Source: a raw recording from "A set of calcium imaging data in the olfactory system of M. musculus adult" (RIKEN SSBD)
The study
In vivo two-photon GCaMP imaging of sensory neuron cell bodies, their axon terminals in glomeruli, and mitral/tufted cells, comparing activity during nasal airflow and during odors at several dilutions.

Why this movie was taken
It is one trial of a concentration series (acetophenone and guaiacol) in a living, tracheotomized mouse. GCaMP3 (brighter when calcium rises) reports mitral/tufted cells in the olfactory bulb, inferred to be their dendrites in glomeruli. Odor: acetophenone 1:8100 (from the file label). Artificial sniffing, one cycle per 0.6 s (inferred). Stimulus times are not recorded; onset near 55 s is inferred from other sampled trials of the series, and odor end is unknown. Both panels show the same 509 x 24 µm strip, 0.66 µm per pixel. Top: gray fluorescence, fixed contrast, lightly smoothed. Bottom: dF/F against the 48-53 s mean, 4 µm blur, offset not subtracted: black no change, red +30%, yellow +80%, white +150% or more, blue -25%, cyan -50%. 207 frames, 0.106 s apart, each the mean of 3 scans, covering 48.0-69.8 s of a 73 s recording. No motion or bleaching correction. Not chosen for content; it may be uneventful.

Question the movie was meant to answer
Does fluorescence along the strip change around the inferred odor time or with the sniff cycle, and if so where, when and in which direction?

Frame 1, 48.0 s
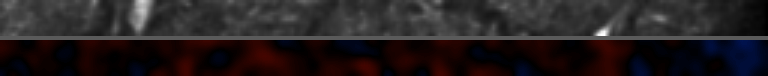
Mitral and tufted cells, the output neurons of the olfactory bulb, are at rest or only weakly active here, before the inferred odor time. Each typically sends one apical dendrite into a glomerulus, where its tuft receives glutamate from the axons of sensory neurons sharing one odorant receptor. Local periglomerular, short-axon and granule cells inhibit them, so a glomerulus can be excited or suppressed. From other work, sensory neurons also respond to the pressure of airflow, so sniffing alone can drive the bulb rhythmically. In this tracheotomized mouse, artificial sniffs draw air through the nose about every 0.6 s. The trial probes whether dilute acetophenone adds to, or reshapes, that airflow-driven activity.

GCaMP3 fills a mottled felt of fine processes, probably tuft dendrites in glomerular neuropil, with darker gaps that may be vessels or unlabelled cells. Two much brighter, tapered structures are probably thicker dendrites or strongly expressing cells; their brightness reflects indicator content as much as calcium. Fluorescence departs from baseline only in weak, scattered patches, mostly slight increases, with no glomerulus-sized domain standing out. The decrease at the dimmest end is unreliable because so little signal is there. One frame cannot reveal a sniff rhythm.

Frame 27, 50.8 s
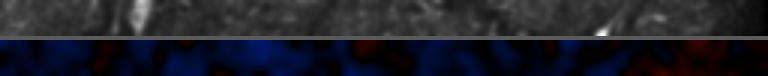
The mitral and tufted cell dendrites are already being driven at the sniff rate, before any odor. In the neuropil on both sides of the larger tapered structure, fluorescence rises and falls by about 5-6% either way every 0.60 s, with highs near 48.6, 49.3, 49.9 and 50.4 s and lows between, including the one at 50.8 s. Dendrites beyond the smaller tapered structure swing by about 4%, lagging by about 0.05 s. The neuropil just before that smaller structure swings by less than 1%.

This patchiness fits airflow exciting the sensory neurons of some glomeruli and not others. In earlier work, airflow activated sensory axons in about half of glomeruli, and mitral cell dendrites in about 80% [PMC13116878]. Each fall takes about 0.3-0.35 s, which GCaMP3 can follow; in beating heart cells it decays in roughly 0.22-0.25 s [PMC4630588]. Tissue movement is a weaker explanation, since sideways shifts are only hundredths of a micrometer and one stretch stays nearly still; some shift in depth could still add to it. No glomerulus has a lasting response.

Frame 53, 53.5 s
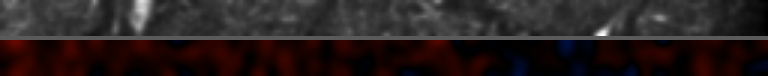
The mitral and tufted dendrites keep following the artificial sniffs, still before the inferred odor time. In the neuropil between the larger tapered structure and the middle of the strip, highs come at 51.1, 51.7, 52.2, 52.9 and 53.4 s, each about 5-9% above baseline and separated by lows of similar depth. The far side of that structure swings in step. By 53.5 s most of the strip is near the top of one more cycle.

Slower, local changes ride on this rhythm. A central stretch climbs to about 10% above baseline near 53.0 s and then fades, and dendrites beyond the smaller tapered structure sink to about 12% below at 52.1 s before recovering. These could be spontaneous changes in input to single glomeruli, or slow drift in focus; the dim end is least reliable. The neuropil next to the smaller structure, which barely follows airflow, stays flat within a few percent. Nothing here is sustained.

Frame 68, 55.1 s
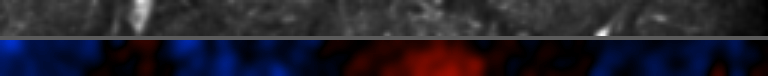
A patch of mitral and tufted dendrites in the middle of the strip may be starting a calcium response, close to the inferred odor onset. It was at or just below baseline until 55.0 s, but at 55.1 s a stretch about 50 µm wide, plausibly part of one glomerulus, stands about 10-20% above baseline. If acetophenone has arrived, its sensory axons would be releasing glutamate onto these tufts. One moment is not enough: a rise of about 10% at 53.0 s faded, so persistence over further cycles is the test.

Both flanks continue the airflow rhythm until now, with highs near 53.4, 54.0 and 54.7 s and lows near 53.8, 54.4 and 55.0-55.1 s. Their present dimming of about 5-9% is the expected low of that cycle, so it is not evidence of odor-evoked inhibition. The central rise begins at the phase when the next sniff should start to excite the bulb, as expected if odor enters with that sniff.

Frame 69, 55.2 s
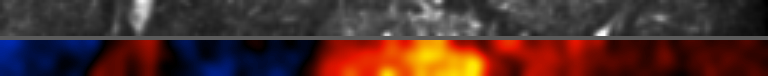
The central mitral and tufted dendrites are now in a strong calcium rise, which supports the response suspected at 55.1 s. In one 0.1 s step their core goes from about 10-20% to roughly 55-75% above baseline, well beyond any earlier swing. Fine processes and puncta there brighten in the raw fluorescence too, which argues against a dF/F artefact of dim tissue. Such a fast, shared rise probably reflects sensory axons releasing glutamate onto many tufts together, with calcium entering through NMDA receptors and voltage-gated channels. Its timing fits acetophenone arriving with this sniff.

The active zone, about 100 µm wide, includes neuropil toward the larger tapered structure at about 20-45%. The stretch on the other side, up to the smaller tapered structure, jumps from near zero to about 20%; it scarcely followed airflow before, so this is the start of its own response. Neuropil around the larger tapered structure begins to rise, by about 10%. Between it and the active zone, behind a sharp edge, and on its far side, dendrites stay 5-8% below baseline, though the airflow rhythm should be lifting them by now.

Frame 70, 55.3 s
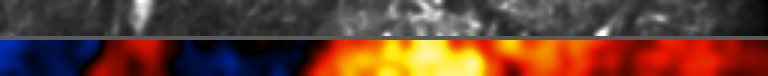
The calcium response is spreading through several populations of mitral and tufted dendrites. The central tufts climb further, to roughly 100-120% above baseline at their core, while the stretch up to the smaller tapered structure doubles from about 20% to 40%. Dendrites beyond that structure jump from about 8% to 28% in the same 0.1 s step, far more than their earlier swings of about 5%, although amplitude at the dim end is uncertain. Scattered light from the core could add to the nearest rise, but hardly 150 µm away. Neuropil around the larger tapered structure reaches about 15-20%. Several glomeruli therefore probably receive acetophenone-driven input within one sniff, with different strengths and delays.

The neuropil between the larger structure and the core, and that on its far side, stays about 4-9% below baseline. An airflow high was due here, about 0.6 s after the one at 54.7 s, and it is missing. The dimming is no deeper than an ordinary low, so what may be inhibited is the airflow response itself. One missed high is only a first hint.

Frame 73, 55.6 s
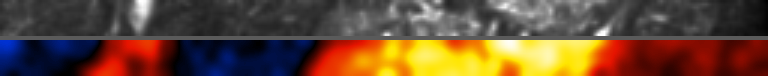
The mitral and tufted dendrites next to the first active patch are now in their own strong calcium rise, probably as a second glomerulus. Over about 75 µm, up to the smaller tapered structure, they climb from about 55-65% to 90% above baseline on average, with the clearest step at 55.6 s. Meanwhile the first core falls from its peak near 100% at 55.4 s to about 75%, so scattered light from it cannot explain its neighbour's rise. The step comes about 0.4 s after this group's first rise at 55.2 s, as if the next sniff's odor were arriving; later-firing sensory axons would look similar.

Beyond the smaller tapered structure the dendrites fall from nearly 30% to 14%. Their first rise was well above their airflow swings, so it was probably one sniff's odor response, now decaying. The two sides of that structure therefore belong to at least two groups. Neuropil around the larger tapered structure keeps rising, to about 20-25%. Its surroundings remain about 5-8% below baseline, still without an airflow high.

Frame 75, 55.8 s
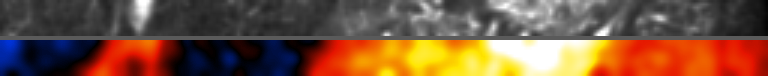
The second group of mitral and tufted dendrites is still gaining calcium and is now the most active part of the strip. It climbs from about 90% to 130% above baseline on average, and passes about 140% over nearly half of its area, while the first core holds near 70-75%. This divergence supports separate glomeruli, probably with different sensory input or local inhibition. Starting slightly later than the core, this group has nevertheless grown stronger, so its lag does not mean weak acetophenone sensitivity.

Beyond the smaller tapered structure, dendrites jump from about 20% to 40% in the last 0.1 s, with puncta brightening in the raw fluorescence. Their previous rise came about 0.6 s earlier, at 55.2-55.3 s, so the next sniff is probably driving them again. Neuropil around the larger tapered structure reaches nearly 30%. On both sides of that zone the dendrites remain 2-9% below baseline, with no return to the highs that airflow gave them before the odor.

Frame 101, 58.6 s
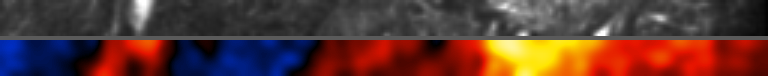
The main groups of mitral and tufted dendrites now separate in time: the first core responds mostly to the first sniff, while its neighbour responds to every one. The first core falls from about 75% above baseline to 45% by 56.3 s and 30% by 56.8 s, then declines slowly with small sniff-timed rises. Its drive probably weakened quickly, through sensory adaptation or periglomerular inhibition. The second group peaks every 0.6 s, near 134% at 56.5 s and still about 100% at 58.3 s, with lows falling from 110% to about 70%; 58.6 s is such a low. Dendrites beyond the smaller tapered structure do the same between about 30% and 60%, peaking about 0.1 s later, as expected if glomeruli fire at different sniff phases. Neuropil around the larger tapered structure reaches 37% at 57.1 s.

On that structure's far side the airflow rhythm is nearly gone, under 1% instead of 6%, with fluorescence held at or below its former lows. Toward the first core the rhythm is halved or less. Sniffs clearly continue, so the odor is suppressing airflow-driven activity there. About a third of mitral and tufted cells show odor-evoked suppression in other work [PMC6597857].

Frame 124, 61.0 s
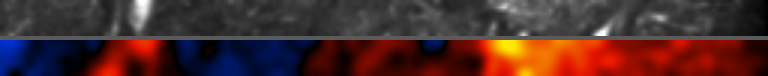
The second group of mitral and tufted dendrites keeps answering each sniff, ever more weakly, and then misses one level. Its highs slip from about 93% above baseline at 58.9 s to 76% at 60.6 s and its lows from 64% to 58%, before it drops to about 47% at 61.0 s, below its earlier lows. Dendrites beyond the smaller tapered structure peak at 43-49% until 60.7 s and have fallen to about 20%. The slow decline probably reflects adaptation; the last drop, shared by several groups, suggests that odor delivery is ending. The first core, still weakly sniff-timed, has declined to about 7-10%.

Airflow responses outside these groups recover unequally. Toward the first core, the neuropil's rhythm grows again, with highs rising from about -1% to +4% by 60.6 s, so its suppression is loosening while odor responses persist. On the far side of the larger tapered structure the neuropil stays flat and sinks to about 10-14% below baseline, so its airflow drive remains suppressed. Movement shared by the strip would not spare that side.

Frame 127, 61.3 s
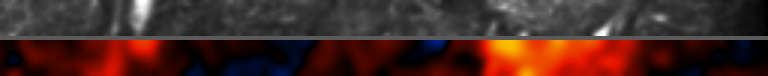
The far side of the larger tapered structure is released: its mitral and tufted dendrites recover the airflow response that was missing throughout the odor period. They go from about 12% below baseline at 60.9 s to 8% above at 61.2-61.3 s, a high comparable to those before the odor. Neuropil toward the first core rises in step, from about -6% to near zero.

At the same time the odor responses are ending. Dendrites beyond the smaller tapered structure fall from about 20% to near baseline, with no new peak, and the second group gains only about 3% at 61.1-61.2 s before slipping to about 42%. One group losing drive as another regains its rhythm is what withdrawal of the odor would produce, if odor both excited some glomeruli and suppressed airflow input to others. A tilt of the tissue is less likely, because it would not explain six seconds of lost rhythm. Lateral inhibition or an odor effect on the sensory neurons themselves could have caused the suppression. The first core is near 3-7%.

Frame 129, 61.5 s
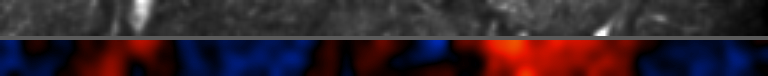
The second group of mitral and tufted dendrites loses more of its calcium response while the rest of the strip passes through a sniff-cycle low. The group falls from about 42% to 25% above baseline in 0.2 s, dimming across its whole width. With no further odor-driven input, calcium clearance and GCaMP3 decay would nearly account for this. Neuropil around the larger tapered structure, which also responded through the odor period, falls from about 20% to 10%.

The far side of that structure drops from 7% above to 3% below baseline, and the neuropil toward the first core from near zero to about 8% below. Both had been high at 61.2 s and are at the lows of the same airflow cycle, so the dip is timed by the sniff rather than being a new inhibition. Dendrites beyond the smaller structure go slightly below baseline, as their odor response finishes. The first core is within a few percent of baseline.

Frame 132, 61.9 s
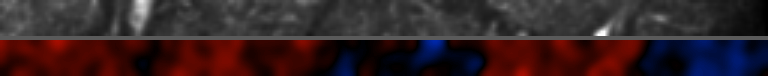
The second group of mitral and tufted dendrites has nearly lost its calcium response, falling steadily from about 25% to 10% above baseline in 0.3 s. Its formerly strongest part no longer stands out. The loss is near-exponential, with a time constant of roughly 0.4 s, as expected of calcium clearance and GCaMP3 decay once odor-driven input has stopped. The thick process and its zone lose the last of their response in the same way, from about 10% to 6%. The first core is now at or slightly below baseline.

On both sides of that zone the airflow response is back. Neuropil on the far side climbs from 3% below baseline to 10% above, and that toward the first core from 8% below to 10% above, about 0.65 s after their last highs. Both now exceed most of their highs before the odor. That the thick process fades while its surroundings brighten follows from one losing its odor response as the others regain airflow drive. Dendrites beyond the smaller structure stay about 5% below baseline, without a clear swing.

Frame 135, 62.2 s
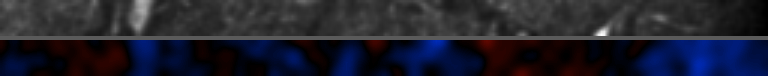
The mitral and tufted dendrites of the second group have finished their odor-period response, easing from about 10% to 3% above baseline, and sensory drive has not returned with this cycle. The zone around the larger tapered structure also reaches baseline, completing its decay.

The airflow rhythm continues on both sides of that zone. Neuropil toward the first core falls from about 10% above baseline to 3% below, and the far side from 10% to zero. Lows near 61.0, 61.6 and now 62.2 s in the neuropil toward the first core, with highs between, fit the cycle of about 0.6 s. A fall spread over 0.3 s is compatible with GCaMP3, whose signal decayed about as quickly when the odor response ended in the zone around the larger structure.

The first core stays about 3-7% below baseline, and dendrites beyond the smaller structure dim further, to about 12% below. Both were driven during the odor, so adaptation of their airflow input, or lingering inhibition, is possible; bleaching or drift would look similar within one trial.

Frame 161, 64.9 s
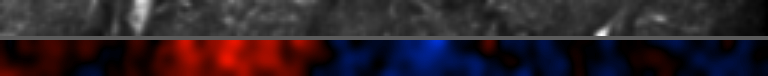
Mitral and tufted dendrites between the larger tapered structure and the first core now respond to each airflow cycle more strongly than before the odor. Over about 95 µm, their highs average 15% above baseline at 62.5 s, then 20-22% at 63.1, 63.7, 64.3 and 64.9 s, with 25-35% in the brightest spots. Each is followed by a low of only 2-4%, so both the swing, about 18% against 12% before the odor, and its mean level have grown.

The gain appears over two or three sniffs after odor responses faded, in tissue whose airflow response was reduced during the odor. A rebound, such as release from lateral inhibition, or recovery of previously suppressed sensory neurons would fit, but the mechanism is a guess. A border some 10 µm wide separates this zone from the first core, which stays 8-10% below baseline and hardly swings; this favours glomerulus-specific input over movement. The far side of the larger structure swings in step at about its former size. The second group, slightly below baseline, shows no renewed response.

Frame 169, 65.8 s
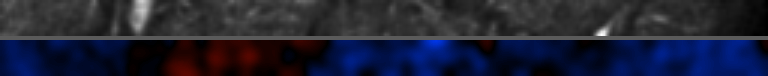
The mitral and tufted dendrites between the larger tapered structure and the first core go on following the sniffs. They reach about 20% above baseline on average at 64.9 and again at 65.5 s, about 0.6 s apart, with lows of 2-4% between and at 65.8 s. Neuropil on the far side of the larger structure swings nearly in step, ending about 7% below baseline.

The shape suits calcium reported by GCaMP3: the highs are reached within about 0.25-0.3 s and the falls take about 0.3 s. Measured from the level these dendrites held during odor suppression, the falls have a time constant of roughly 0.3-0.4 s, much like the decay of the odor responses. Fine processes keep the same arrangement at highs and lows, so a shifting focal plane is not needed, though a little movement in depth could add. The lows stay above those before the odor, so a modest sustained calcium rise may underlie the swings. The first core stays about 10% below baseline throughout, and the second group shows no renewed response.

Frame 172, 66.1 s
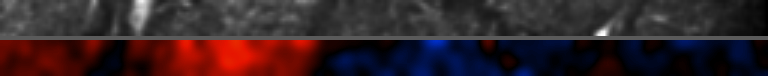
The mitral and tufted dendrites between the larger tapered structure and the first core are driven through another swing, probably by the next artificial sniff. They climb from about 4% above baseline to 22% on average, with 25-35% in the brightest spots, mostly by 66.0 s, then level off by 66.1 s. This high comes about 0.6 s after the one at 65.5 s and is no larger, so the rhythm is repeating rather than building. Neuropil on the far side of the larger structure rises in step, from 7% below baseline to 10% above.

Sensory axons firing together with airflow could load the tufts with calcium at this speed, and brightening puncta fit that. The thick process between the two zones barely changes, so uniform brightening is excluded. Dendrites beyond the smaller structure recover by about 10%, a little later. The first core stays about 8-10% below baseline beyond its sharp border and hardly swings, and the second group stays near baseline, so the odor-period response has not returned.

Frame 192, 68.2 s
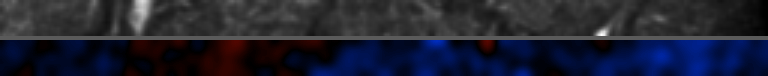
The mitral and tufted dendrites between the larger tapered structure and the first core keep following the sniffs, with no new odor response. Their highs average 24% above baseline at 66.7 s, the largest yet, then 19% at 67.3 and 67.8 s; the lows between fall to 4%, 4% and 1%, and 68.2 s is another low, at 2%. Airflow drive may be easing slightly after the peak at 66.7 s, but three cycles are too few to show a trend.

The low is now close to baseline, so any sustained calcium rise is small; mostly the upswings are larger than before the odor. Falls of about 17-20% over 0.3 s remain within what GCaMP3 can report. Neuropil beyond the larger structure swings in step, and dendrites beyond the smaller one do so with a lag of up to 0.1 s, reaching 13% below baseline at 68.2 s. The first core stays about 8-10% below baseline with swings of only 1-2%, so it has lost most of its former airflow response. Adaptation or lingering inhibition could explain that loss better than bleaching, which would not remove a rhythm measured relative to baseline.

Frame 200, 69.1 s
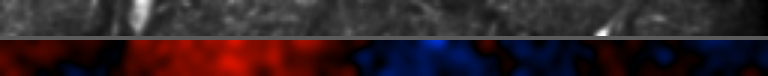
The mitral and tufted dendrites between the larger tapered structure and the first core go through a full swing and rise again. From about 2% above baseline they jump to 12% in 0.1 s, peak near 19% at 68.5 s, return to about 2% by 68.8 s and reach 18% by 69.1 s. Peaks 0.6 s apart match the inferred sniff cycle, and the highs hold at the level of 67.3-67.9 s, so airflow drive is not visibly easing further.

The rise takes about 0.2-0.3 s and the fall about 0.3 s, which fits synchronized sensory input followed by calcium clearance. The far side of the larger structure swings in step by about 5% either way, and dendrites beyond the smaller one by a similar amount with a slight lag, both smaller than in this zone. Such graded, separately timed swings suit glomeruli with different airflow sensitivity better than movement of the whole tissue. The first core stays about 8-12% below baseline, and the second group shows no renewed odor response.

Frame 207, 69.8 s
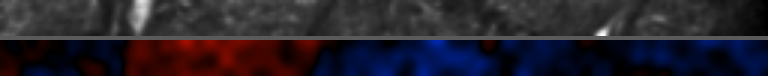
The mitral and tufted dendrites between the larger tapered structure and the first core are driven through one more swing, ending the movie in the sniff rhythm, not the odor response. They fall from about 18% above baseline at 69.1 s to baseline at 69.4 s, climb back to 19% within 0.2 s, hold until 69.7 s, and drop to about 9% by 69.8 s.

This repeats the steep rise and slightly slower fall of the preceding cycles, fitting synchronized sensory axon input followed by calcium clearance. Puncta brighten without sideways displacement. The far side and dendrites beyond the smaller structure reach their lows at the same time, as expected of a shared sniff, while the neuropil between them that belongs to the two strongest odor responses barely moves.

The first core stays about 7-10% below baseline and the second group about 2-4% below it: the glomeruli with the strongest odor-period rises are not those now swinging most.

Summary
Mitral and tufted cells collect sensory-neuron glutamate through dendritic tufts in glomeruli, where local interneurons inhibit them; airflow also drives this circuit. From 48 to 55 s, dendrites in several parts of the strip rose and fell by about 5-6% every 0.60 s, while one stretch, the later second group, swung by under 1%. At 55.1-55.4 s, dendrites in the middle rose abruptly to about 100% above baseline, probably as acetophenone-sensitive axons fired together. The second group, toward the smaller tapered structure, began at 55.2 s, averaged about 130% by 55.8 s and then peaked with every sniff, declining to 76% at 60.6 s. The first core had fallen to about 30% by 56.8 s. Dendrites beyond the smaller structure and a zone around the larger one also responded. Meanwhile the airflow rhythm nearly vanished on the far side of the larger structure and was roughly halved between it and the first core. From 61.1 s the rhythm returned as odor responses faded, gone by about 62.2 s. Between the larger structure and the first core it then exceeded its earlier size, with highs of about 20%.

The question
Yes, fluorescence changes both near the odor time and with the sniff cycle, and the odor reshapes the sniff response. Increases start at 55.1 s centrally and by 55.3 s reach the dim end; at 61.3 s only the second group remains strongly active. The match to acetophenone is inferred, because this trial has no recorded stimulus time or blank. The sniff rhythm is present before the odor, strengthens to about 10-12% either way in the second group and beyond the smaller structure during it, and persists to the end (64.9 and 69.8 s show the late zone). It also decreases: on the far side the swing falls from about 6% to under 1% for nearly 6 s, with fluorescence 6-14% below baseline. This is odor-period suppression of airflow-driven activity. Falls take about 0.3 s, within GCaMP3's reach, and sideways movement is negligible; some movement in depth is not excluded.

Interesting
First, odor suppresses the airflow response in some dendrites while exciting others. I am confident of the effect: in four other trials of the strip, with either odor, both areas also lost much of their rhythm and regained it afterwards. The cause is open: lateral inhibition in the bulb, or suppression of the sensory neurons themselves. Imaging sensory axon terminals in these glomeruli, with and without local GABA receptor block, would separate these.

Second, adjacent groups responded differently, one mainly to the first sniff and one for over five seconds. The first core also answers acetophenone far more than guaiacol in the other trials, while its neighbour answers both strongly, so separate glomeruli are likely. Differences in adaptation or presynaptic inhibition could set their time courses.

Third, after the odor the zone between the larger structure and the first core swings about 40% more than before, while the first core ends about 10% below baseline with less than half its former rhythm. The first looks like rebound, the second like adaptation or lingering inhibition, with moderate confidence, because both recur in the other trials. Blank trials, paused airflow, longer recordings and a calcium-insensitive red marker would test them.

